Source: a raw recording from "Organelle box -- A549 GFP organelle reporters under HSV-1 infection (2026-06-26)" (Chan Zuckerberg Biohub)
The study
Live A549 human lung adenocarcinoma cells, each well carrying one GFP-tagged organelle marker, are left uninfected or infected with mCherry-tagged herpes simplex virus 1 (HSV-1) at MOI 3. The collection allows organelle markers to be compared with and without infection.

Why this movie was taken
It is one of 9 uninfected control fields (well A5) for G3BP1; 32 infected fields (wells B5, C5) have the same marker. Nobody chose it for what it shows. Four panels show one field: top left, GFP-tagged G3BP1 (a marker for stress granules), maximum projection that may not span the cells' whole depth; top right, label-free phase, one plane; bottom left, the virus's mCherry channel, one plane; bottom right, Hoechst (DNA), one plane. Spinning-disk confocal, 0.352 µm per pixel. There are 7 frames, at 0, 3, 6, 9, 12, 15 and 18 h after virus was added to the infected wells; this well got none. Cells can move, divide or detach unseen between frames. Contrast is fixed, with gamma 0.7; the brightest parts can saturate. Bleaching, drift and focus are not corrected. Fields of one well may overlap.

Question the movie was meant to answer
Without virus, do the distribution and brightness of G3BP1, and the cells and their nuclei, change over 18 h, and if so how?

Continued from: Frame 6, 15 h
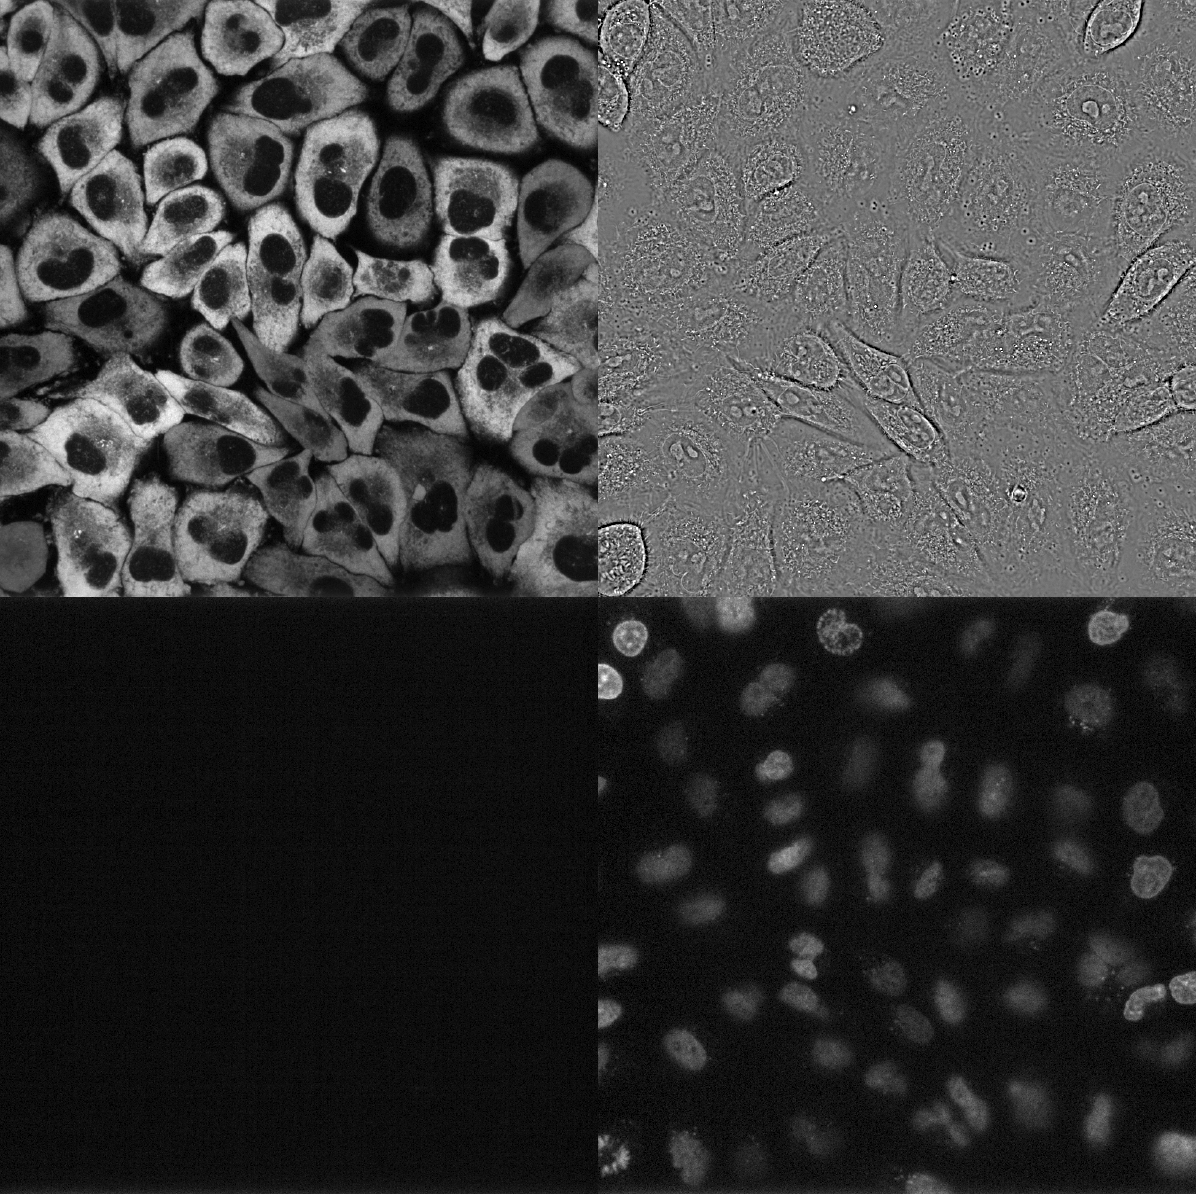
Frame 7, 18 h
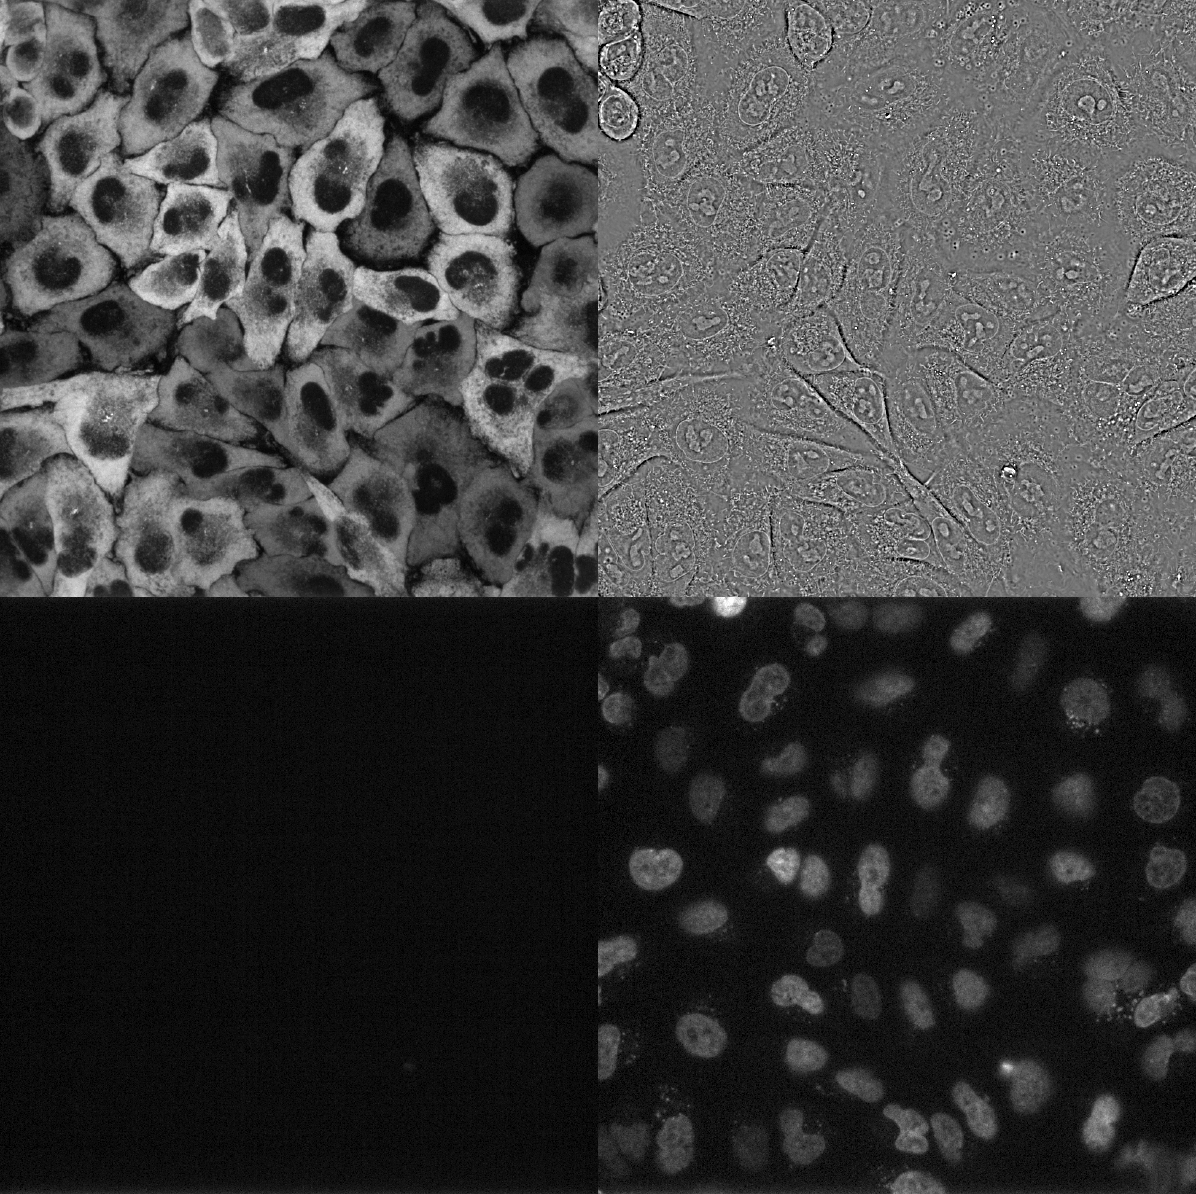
The uninfected cells have moved from a burst of division into re-spreading, making a nearly continuous, crowded layer that covers about four-fifths of the field. The prophase cell at the top is apparently now two small cells, one with its DNA in two bodies, and small refractile cells in the upper-left corner look like further new daughters. The rounded corner cell's place now holds two flattened, similarly dim cells with a boundary between their nuclei, so that mitosis probably ended in full cytokinesis.

The central daughter whose nuclear space was compartmented now has one mostly smooth, oval nucleus. Its compartments probably merged or rounded out in early G1, which fits a nucleus that was still reassembling better than lasting separate nuclei. Lobed and multicompartment nuclei persist elsewhere.

Migration continues despite crowding: a bright cell trails a long process, and a bright spindle has pushed between lower cells.

G3BP1 remains diffuse with sparse perinuclear specks. Softer nuclear borders probably reflect focus, not nuclear entry. Over 18 h, growth and movement reshaped this field without a visible stress-granule wave.

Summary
G3BP1 is an RNA-binding protein that, in other cells, condenses with untranslated mRNA into stress granules when translation initiation stalls. In these uninfected A549 cells it stayed dispersed in the cytoplasm and largely excluded from interphase nuclei from 0 to 18 h, with only sparse, mostly perinuclear specks. The cells themselves changed greatly: nuclei in view rose from roughly 40 to 70, and cell cover from about a third to four-fifths of the field. A cell cut by the field edge was probably already in mitosis at 0 h. From 0 to 6 h the cells spread, migrated and pressed against one another. At 9 h one was caught in late anaphase or telophase, with two separated chromosome sets in rounded halves. By 12 h these halves had become spread daughters, while other cells were in metaphase and anaphase and several small, refractile pairs had probably come from unseen divisions. At 15 h two more cells were in mitosis, and daughters and migrants had closed most of the open substrate. By 18 h the field was a nearly continuous, crowded layer. G3BP1 formed no visible granules in mitotic cells, so neither division nor crowding triggered a detectable stress-granule response.

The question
The movie answers clearly for granules larger than specks: without virus, G3BP1 kept its diffuse cytoplasmic distribution in all seven frames. A count of isolated puncta stayed at 7 to 13 per frame, whereas the same count rose from 16 to 87 and from 18 to 84 in two infected fields. Granules that formed and dissolved within a 3 h gap would be missed. It answers only partly for brightness. Median cytoplasmic G3BP1 fell by nearly a fifth from 0 to 18 h, while total signal per nucleus ended close to its starting value, so spreading into thinner cells could explain much of the dimming; bleaching, focus and saturation are uncorrected, and cells differed widely throughout. Cells and nuclei clearly changed: cells multiplied and crowded (compare 0 with 18 h; divisions at 9, 12 and 15 h), though some arrivals migrated in. Lobed and multiple nuclei were present from 0 h, so they do not indicate infection. Faint mCherry (3, 6, 9, 12 and 18 h) marks one piece of probable debris carried with its cell.

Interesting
1. Nuclei became lobed within 3 h of a clean-looking anaphase (9 to 12 h), and one compartmented daughter nucleus at 15 h was smooth by 18 h. Lobing may partly be a passing stage of nuclear reassembly. Moderately sure, as identities cross 3 h gaps. Test: image lamin and histone reporters every few minutes through mitosis.

2. A bright cell with several nuclear bodies stayed recognisable from 3 to 18 h without dividing, as did a central binucleate cell, yet two other apparently binucleate cells divided (by 12 and 15 h). Multinucleation alone therefore does not stop division here. A549 cells keep wild-type p53 (PMC6835885), but work in human fibroblasts found no checkpoint for tetraploidy itself and blamed damage for arrest (PMC554097). The undivided cells could be arrested or simply cycling slowly. The persistence is fairly sure, the arrest a guess. Test: track for several days with a FUCCI reporter, then stain for p21.

3. Small Hoechst specks surround some nuclei and increased late (8 counted at 0 h, 44 at 18 h); a second uninfected field showed a similar rise (10 to 54), a third hardly any. They could be micronuclei, mitochondrial DNA, dye in lysosomes or mycoplasma; focus could alter their number. Low confidence in their identity. Test: z-stacks with lamin, mitochondrial and lysosomal markers, plus mycoplasma PCR.

